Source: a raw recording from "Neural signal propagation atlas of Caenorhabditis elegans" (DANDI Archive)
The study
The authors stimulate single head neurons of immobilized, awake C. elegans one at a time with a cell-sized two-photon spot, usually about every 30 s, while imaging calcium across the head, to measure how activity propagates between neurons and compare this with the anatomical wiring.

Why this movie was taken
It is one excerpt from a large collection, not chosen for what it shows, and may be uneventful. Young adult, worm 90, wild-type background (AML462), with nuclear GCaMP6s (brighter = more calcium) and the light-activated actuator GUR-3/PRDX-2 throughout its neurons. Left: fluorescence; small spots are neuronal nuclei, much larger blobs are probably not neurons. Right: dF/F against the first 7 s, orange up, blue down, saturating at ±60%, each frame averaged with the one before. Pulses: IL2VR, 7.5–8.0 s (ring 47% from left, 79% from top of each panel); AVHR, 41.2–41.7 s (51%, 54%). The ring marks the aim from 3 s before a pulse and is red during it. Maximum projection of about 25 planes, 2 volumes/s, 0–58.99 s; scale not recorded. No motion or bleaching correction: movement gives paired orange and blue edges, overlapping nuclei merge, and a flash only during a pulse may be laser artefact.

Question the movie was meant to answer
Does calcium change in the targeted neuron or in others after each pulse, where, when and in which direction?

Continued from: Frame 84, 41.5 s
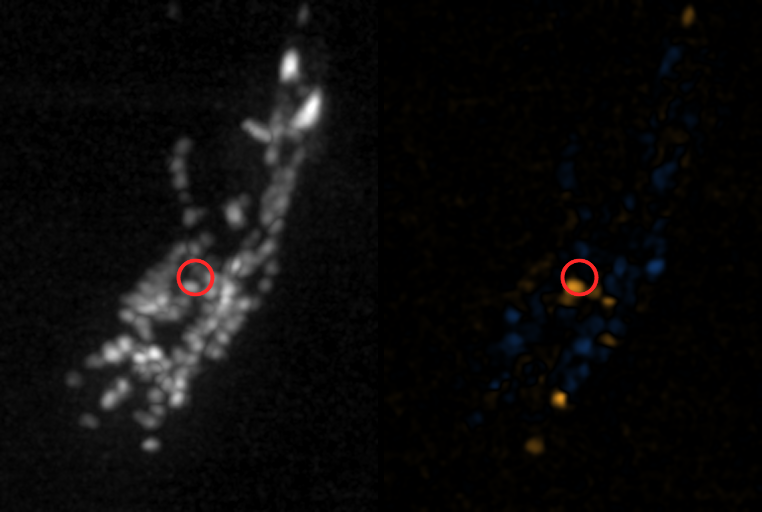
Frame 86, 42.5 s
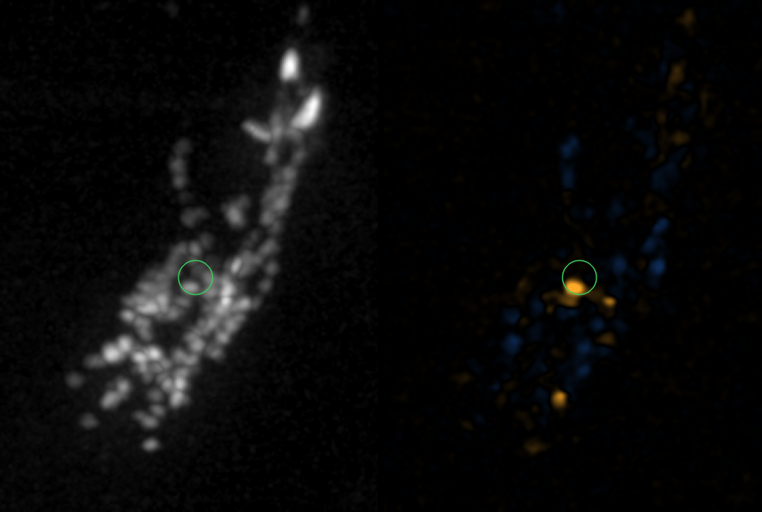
No light-evoked rise can be separated from activity already present in the targeted neuron. The nucleus in the anterior half of AVHR's spot brightens at 42.0 s and is fainter again at 42.5 s. One of the large, probably non-neuronal bodies brightens and fades in the same two volumes, so a small change in depth probably produces this flicker. Allowing for it, the nucleus stays about 80–90% above baseline, the same plateau as just before the light. Stray stimulation light also brightened the whole field faintly at 41.5 s and is carried by averaging into the signal at 42.0 s.

GUR-3/PRDX-2 may still act. In other recordings of this dataset, targeted nuclei started to rise roughly 1–4 s after a pulse, so it is early. But a cell already holding so much calcium leaves little room to see a further increase.

No spread is convincing. The separate chain of nuclei dims further by 42.5 s while the frontmost nucleus fades, both in keeping with slight movement. The small raised neighbour beside AVHR and the rise in IL2VR's nucleus both predate the pulse.

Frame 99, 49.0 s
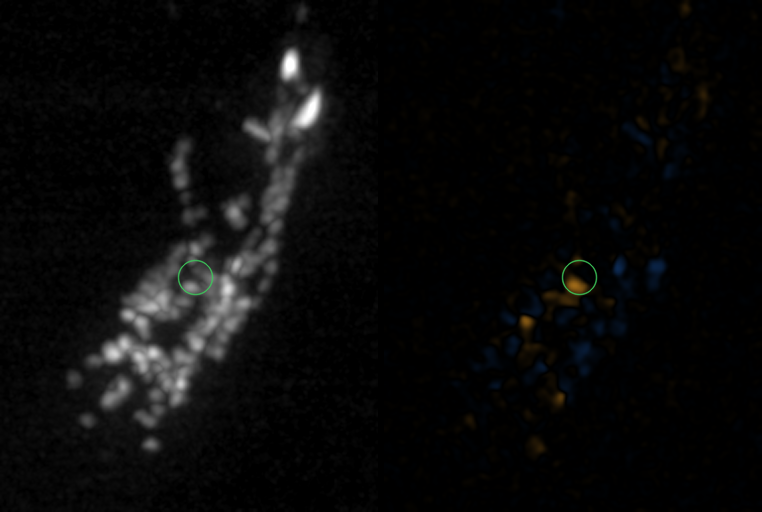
The neuron in the anterior half of AVHR's spot shows no clear light-evoked step. Its nucleus stays about twice its baseline brightness from 43.5 to 45.0 s, hardly above the plateau it held before the pulse, then declines by 46.0 s to a moderate rise of roughly 65% that persists at 49.0 s. A small evoked addition could be hidden, but the simplest reading is spontaneous activity that began well before the light and now partly subsides.

IL2VR's nucleus follows a similar course without being stimulated: it peaks at about 70% above baseline around 43.5 s, stays high until 45.5 s and falls to roughly 10–15% by 49.0 s. The parallel decline fits a shared spontaneous episode. The small neighbour beside AVHR also weakens.

A nucleus farther forward, among low neighbours, starts to rise around 44 s and is 30–40% raised at 46.0–49.0 s. Its delay of a few seconds would suit a slow downstream response to AVHR, but one trial cannot separate that from the spontaneous changes elsewhere. Across the head, nuclei change no more after this pulse than in an ordinary few seconds. Two discrete nuclei behind AVHR stay low, without deepening clearly enough to suggest inhibition.

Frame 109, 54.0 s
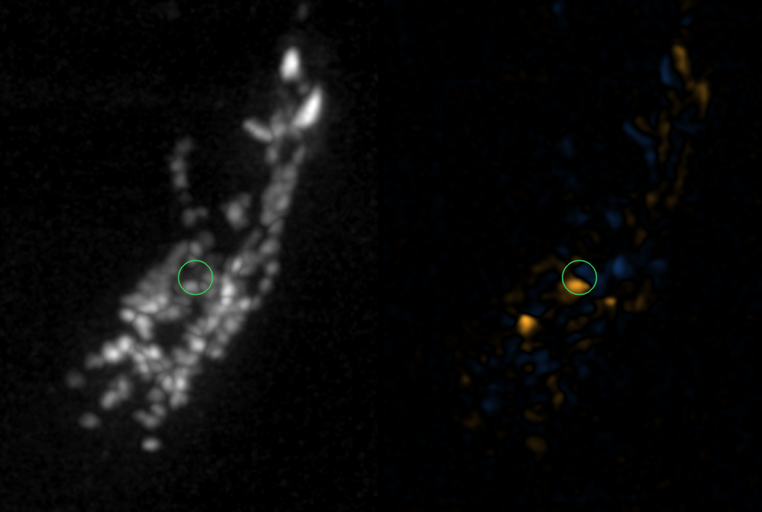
A nucleus forward of AVHR is probably gaining calcium slowly. It dips briefly at 50.0 s, then strengthens to about 70% above baseline by 53.5–54.0 s, about 12 s after the pulse, as a compact spot whose low neighbours have mostly faded. That makes displacement a weaker explanation. A slow downstream effect, perhaps through peptides or several synapses, is possible, but a single trial cannot exclude spontaneous activity, which has been plentiful since about 34 s.

The neuron in the anterior half of AVHR's spot does not keep declining: it fluctuates, then brightens again from 51.5 s. Renewed spontaneous activity could do this. A dip deepens right beside it, within the spot, as paired edges sharpen on the large, probably non-neuronal bodies, so a small head shift probably inflates the rise. IL2VR's nucleus does not join in; it remains only about 15% raised. The separate chain dips at 50.0–50.5 and 52.5 s, again suggesting movement. Of the two low nuclei behind AVHR, the outer one drifts back toward baseline by 54.0 s, giving no support for sustained inhibition.

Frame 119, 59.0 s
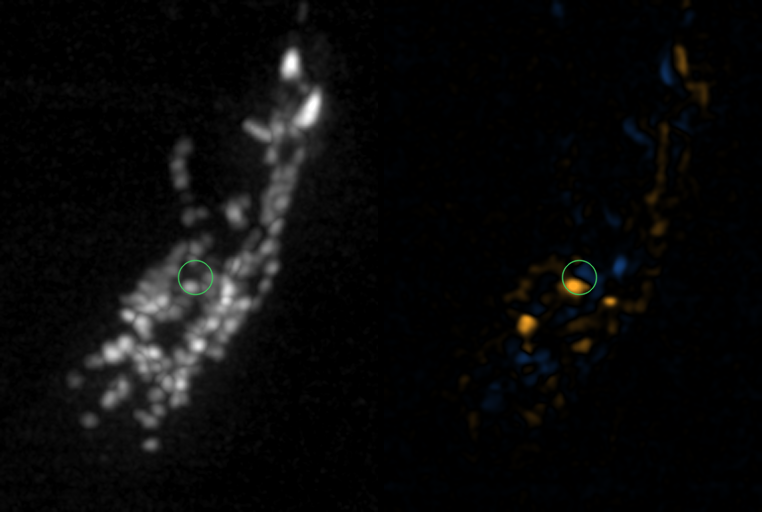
The neuron in the anterior half of AVHR's spot probably keeps its calcium raised to the end, about 17 s after the pulse. Its nucleus is about 90% above baseline at 56–59 s and stands out clearly in the fluorescence by 59.0 s. Sustained depolarization could do this, but it had reached the same level before the light, so repeated spontaneous activity fits at least as well. The dip beside it persists, so a small lasting displacement may inflate the rise.

The nucleus farther forward weakens at 55.0–55.5 s, then recovers by 57.0 s to its highest level, about 75% above baseline, and holds. Movement may modulate a rise that is probably real.

Meanwhile the long dips reverse: mid-head nuclei and the outer flank nucleus return to baseline or just above by 59.0 s. Permanent bleaching cannot undo itself, so these neurons more likely became less active and recovered, or moved back in depth. One nucleus behind AVHR stays low, about a third down, deepening only gradually since before the pulse.

Overall, neither target shows a separable response to its pulse, and neither spread nor inhibition is established.

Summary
Head neurons of this awake, immobilized worm signal through chemical synapses, gap junctions and peptides. Light on GUR-3/PRDX-2 should depolarize one cell and admit calcium, which nuclear GCaMP6s reports with a delay. From about 1 s, before any light, one mid-head nucleus dimmed steadily, reaching nearly half below baseline by 20–33 s; other mid-head and flank nuclei followed more weakly, while the frontmost nucleus slowly brightened. After the IL2VR pulse (7.5–8.0 s), IL2VR's nucleus stayed flat until about 37 s. The network then reversed around 34–36 s: a flank nucleus brightened and the dimmed mid-head nucleus recovered. That nucleus lies in the anterior half of AVHR's spot and was about 90% above baseline before AVHR's pulse (41.2–41.7 s). IL2VR's nucleus rose too, to about 70% by 43.5 s, then faded by 50 s. The AVHR nucleus fell to a moderate rise by 46 s, climbed again from 51.5 s and was still raised at 59.0 s, alongside a nucleus farther forward. Most long dips had reversed by then.

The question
The movie shows calcium changing strongly, but not clearly because of either pulse. IL2VR's nucleus stayed within about 10% of baseline for the seconds after its pulse, although the same nucleus later rose by 60–70%, so a sizeable response would have shown. At AVHR's spot, the nucleus averaged about 90% above baseline before the pulse and about 100% after it, a difference within its flicker. The apparent fall at 41.5 s and rise at 42.0 s were shared by a large, probably non-neuronal body, so they were mostly movement in depth. A small evoked component could be hidden. In other recordings of this dataset, targets began to rise roughly 1–4 s after light. The forward nucleus rose from about 44 s, with a delay that suits a downstream response, but could be spontaneous. Changes across the head after each pulse were no larger than in ordinary seconds. Falls began before the pulses or followed no clear timing, so neither spread nor inhibition is established.

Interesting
First, the neuron in AVHR's spot went from nearly half below baseline to double it within about 7 s, all before light. Its state could limit its response to stimulation. I am fairly confident of real calcium change, less so that the cell is AVHR. Repeated and sham pulses with neuron identification would test this.

Second, several neurons changed together around 34–36 s, the largest network-wide change in the recording, and IL2VR's nucleus joined about 2 s later. A spontaneous switch in brain state could do this; slight head movement at the same time lowers my confidence to moderate. A calcium-insensitive nuclear marker would separate activity from displacement.

Third, the forward nucleus rose over about 10 s after AVHR's pulse. Peptide signalling could act this slowly, but confidence in any link is low. Many trials, with and without AVHR stimulation, in wild-type and *unc-31* mutants (impaired dense-core vesicle release), would test it.

